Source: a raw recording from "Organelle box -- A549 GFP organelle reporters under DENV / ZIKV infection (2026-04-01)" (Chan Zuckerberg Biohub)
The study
Live A549 human lung adenocarcinoma cells, each well carrying one GFP-tagged organelle marker, were imaged in 3D every 6 h on a spinning-disk confocal, uninfected or after Dengue or Zika virus was added, with two wells per condition for this marker. The collection pairs organelle reporters with label-free phase over time.

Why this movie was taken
It is one of 17 Zika fields with this marker (wells A5, A6), not chosen for what it shows; this one is from well A6. Left: GFP-SEC61B, an endoplasmic reticulum marker, as a maximum projection that may not span the cells' whole depth. Right: one plane of phase reconstructed from brightfield, same field. Four frames, at 0, 6, 12 and 18 h after the first; filming began a few hours after virus addition, exact delay and dose not given. Scale 0.352 µm per pixel. GFP is shown at gamma 0.7 with fixed contrast, and the brightest parts can saturate. There is no correction for bleaching, drift or focus. No channel reports which cells are infected, and cells can move, divide or detach unseen between frames.

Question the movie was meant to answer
In a well given Zika virus, do the endoplasmic reticulum signal, cell shape or cell number change over 18 h, and if so, how and in which cells?

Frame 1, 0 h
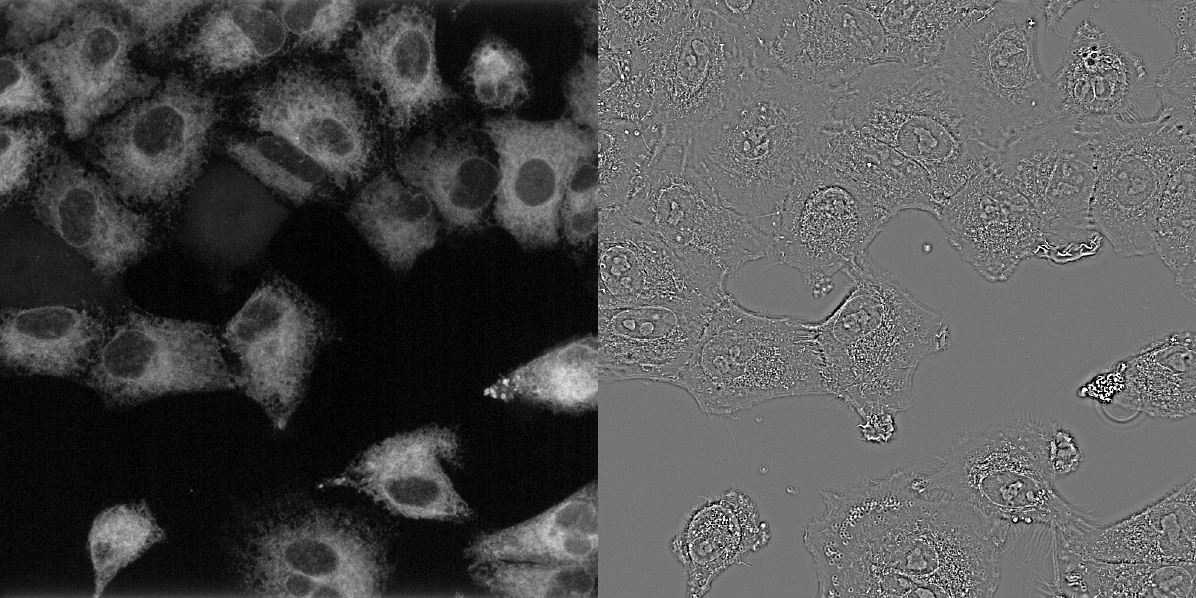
These A549 lung epithelial cells carry GFP on SEC61B, a subunit of the Sec61 channel through which ribosomes feed new membrane and secretory proteins into the endoplasmic reticulum (ER). The marker follows ER membrane, including the nuclear envelope: most cells show a dense perinuclear ER thinning into a lacy peripheral network, with a bright rim around a dark nucleus. Zika depends on this organelle. In other work, its polyprotein is made and processed at ER membranes, which the virus folds into replication compartments, often gathered near the nucleus; late infection can bring vacuoles and death. The movie asks whether such remodelling or cell loss appears here.

At this first time point, a few hours after virus addition, most cells are flat and spread, forming a sheet beside open substrate, with no obvious widespread ER collapse. The population is already uneven. Reporter level varies, and a few cells in the sheet are nearly GFP-negative, probably from low expression. One bright, tapered cell carries ER-marker-positive blobs at its tip, where phase shows dense granules, probably a retracting edge. A compact cell near the upper edge has two SEC61B-rimmed dark ovals that phase shows as nuclei or nuclear lobes, with dense granules beside them, so it is more likely poorly spread, or just divided, than vacuolated. Without an infection marker these cells serve only as a baseline.

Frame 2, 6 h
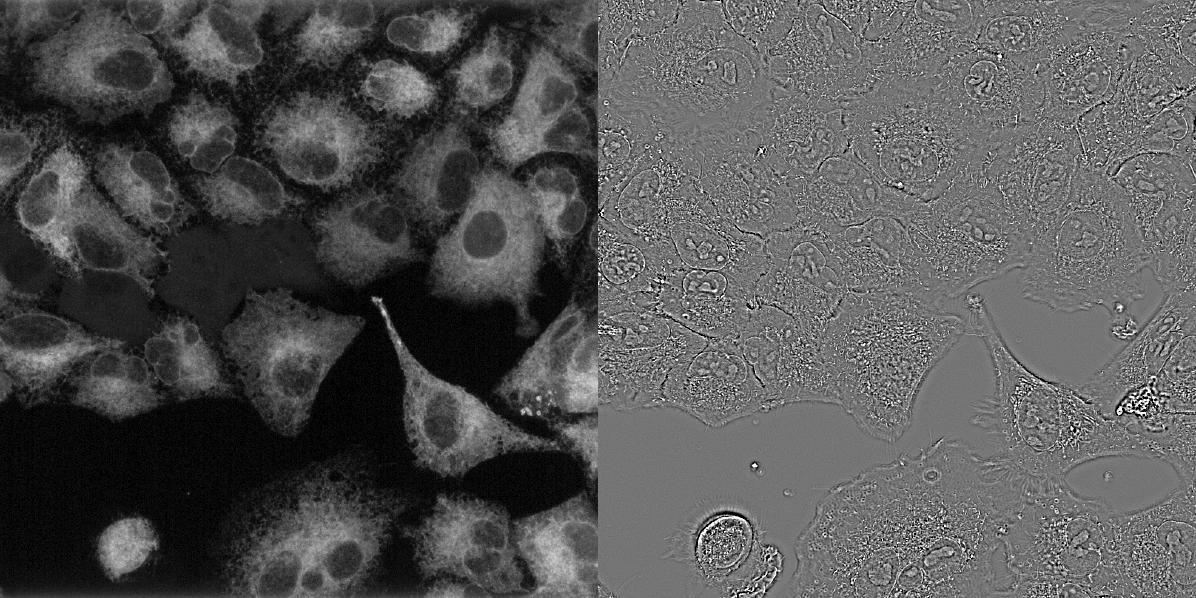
The population is still spreading and probably growing, with no sign yet of virus-driven collapse. The sheet has closed the open notch along its edge, cells now cover about 87% of the field against 73% before, and nuclei are more crowded, including adjacent smaller cells that may be recent daughters, although migration would also add cells. The nearly GFP-negative area now holds at least two neighbouring cells, perhaps from division. The ER keeps its reticular network and nuclear rim, and no compact foci have formed. In several of the more crowded cells, however, the ER already lies mainly to one side of a lobed or indented nucleus.

A cell bordering the open substrate is now stretched between a long, thin ER-containing process and a shorter one, as in migration with a trailing tail. The blob-bearing cell probably persists at the right edge, flatter and dimmer, with the blobs and phase-dense granules retained; thinning could account for the dimming. The lower-left cell has rounded up with a smooth outline, fine retraction fibres and no visible nuclear shadow, which favours mitosis over detachment. The compact cell near the upper edge has probably flattened into the sheet, still with a lobed nucleus.

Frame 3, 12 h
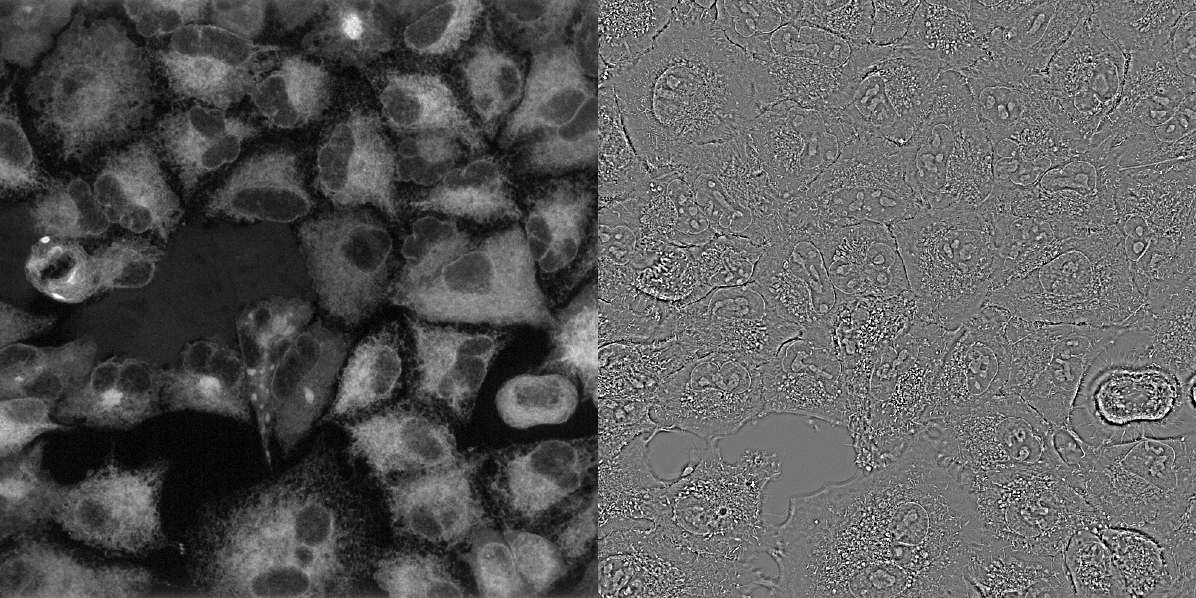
A few cells have now condensed part of their ER into compact, SEC61B-rich foci, the clearest new change. They lie in several cells along the lower edge of the sheet and in one near the top; the larger ones cover about 12-47 µm² and stand two to three times brighter than the ER just around them. A tapered cell holds several smaller clusters along its length. In other work, Zika gathers ER into scattered clusters rich in viral proteins, which grow, merge and converge beside the nucleus (PMC10754076), so these cells are probably infected. Similar foci occur in another field of this well and in the second Zika well, but not in three uninfected fields at this time, which makes reporter aggregation alone less likely.

Broader ER massing beside displaced, indented nuclei is common too, but it had begun by 6 h and also occurs in uninfected wells, so it probably reflects crowding. Peripheral ER remains reticular in most cells.

The sheet has closed much of the gap on the right. A rounded, elongated cell there, its ER surrounding a central SEC61B-poor zone, is probably mitotic; a compact pair below may be daughters. Another rounded cell at the left, with bright ER patches around a dark cleft, could be dividing or dying. Where the lower-left rounded cell stood, a spread cell with a nucleus has appeared, perhaps the same cell or a daughter. The long-tailed cell cannot be followed. The tapered cell lies about 90 µm from where the earlier blob-bearing one stood, so it is probably a different cell.

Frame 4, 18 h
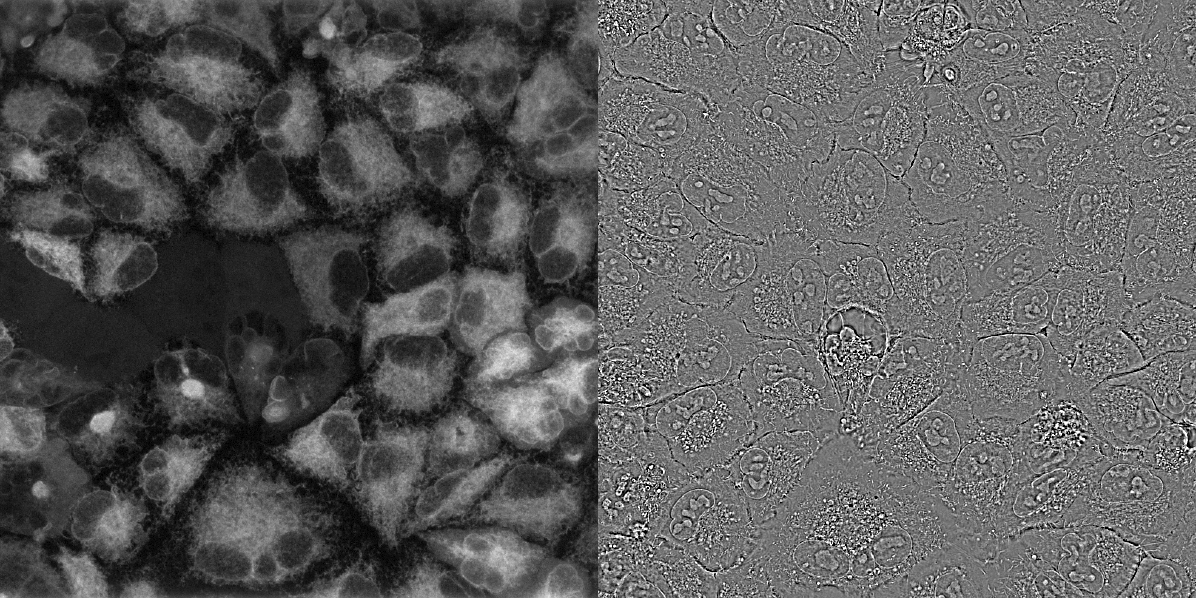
The ER is now split between two behaviours: a polarised but intact network in most cells, and severe local condensation in a few. In two neighbours on the sheet's lower side, probably the focus-bearing cells from 12 h, the focus is larger and rounder, growing from about 34 to 51 and 36 to 42 µm² with little change in peak brightness, beside an indented nucleus and dim surrounding ER. A third compact focus now sits in a dim cell to their left. This fits ER clusters that grow and round up into Zika replication compartments. Foci do not all grow: that of a cell to the right has dimmed. Another cell farther right has a bright ER ring around a dark centre.

Near the top, the earlier focus has probably shrunk to about half its area inside a granular, blebbed cell with SEC61B-positive fragments alongside, so a focus-bearing cell is probably dying. The tapered cell has lost most of its bright clusters and now carries SEC61B-poor vacuoles and a large phase-clear one, although phase still shows its narrow granular tip. A bright lobed body lies against or within its dim neighbour, perhaps an engulfed fragment. In other work, Zika can drive ER-derived vacuoles and paraptosis-like death (PMC6971992), but the cause is not shown here.

Still, the sheet has closed nearly all its gaps. Compact bright cells with multilobed nuclei where the rounded right-hand cell lay may include its daughters, and spread cells occupy the place of the left-hand rounded one, so it probably survived or divided. Visible death is sporadic, and the infection of any one cell remains unproven.

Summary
The ER of these A549 cells makes membrane and secretory proteins through SEC61, and in other work Zika uses the same membranes to build its replication compartments. At 0 h most cells are spread, with lacy ER around mostly smooth, oval nuclei. At 6 h the sheet has advanced over open substrate and holds more cells, so migration and probably division continue; the ER is still reticular, but in the more crowded cells it already lies to one side of lobed nuclei.

By 12 h a few cells carry compact SEC61B-rich foci, and one-sided ER is common. A rounded cell at the right is probably in mitosis. By 18 h, foci in two neighbours, probably those seen at 12 h, are larger and rounder, and another cell to their left also has one; other foci have dimmed or shrunk, one of them in a blebbed, probably dying cell near the top. One cell in the sheet is vacuolated. Most cells nevertheless keep a reticular network, and the sheet is nearly closed. The ER therefore condenses severely in a few cells while the population grows.

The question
The movie answers this partly. ER signal changes: compact foci are absent at 0 and 6 h and appear in a minority of cells at 12 and 18 h. Their overall reporter level hardly changes where cells are present. Cell shape changes too: cells become more compact as the sheet fills, a few round up, and one is vacuolated at 18 h. Cell number in the field roughly doubles, from about 30 to about 60 by eye, through division, migration or both, so there is no net loss, although occasional death may be hidden. The movie alone cannot say which cells are infected. Companion fields help: similar foci develop by 12-18 h in another field of this well and in the second Zika well, but not in three uninfected fields from two wells. The foci are therefore probably linked to Zika. Juxtanuclear massing, lobed nuclei and sheet closure occur in uninfected fields as well, so crowding and growth can explain those.

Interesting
1. SEC61B foci sit beside indented nuclei in cells whose other ER looks dim; two grow by 18 h, to about 40-50 µm², while others fade. In HeLa cells given Zika, ER clusters under 50 µm² merge into perinuclear compartments of 50-300 µm² that multiply from about 16 h after infection (PMC10754076), so these could be early ones. I am fairly confident they go with Zika, unsure that they are replication sites. Staining for NS3 or double-stranded RNA, another ER marker and electron microscopy would test it.

2. Nuclei become more lobed, from mostly smooth ovals at 0 h to many kidney-shaped or segmented outlines, beginning by 6 h. The same happens in uninfected wells as they fill, so pressure from crowding and massed ER, or faulty mitosis, is likelier than the virus. The trend is moderately certain. DNA and lamin labels, scored against infection and local density, would show whether Zika adds to it.

3. The very large cell below the sheet, probably the same one throughout, appears to hold several nuclei or nuclear lobes, yet keeps a reticular ER. It may be a polyploid cancer cell, present before any viral effect, or a product of failed division or fusion. Its identity is fairly likely, its origin unknown. Membrane and DNA labels filmed every few minutes would show how such cells arise.

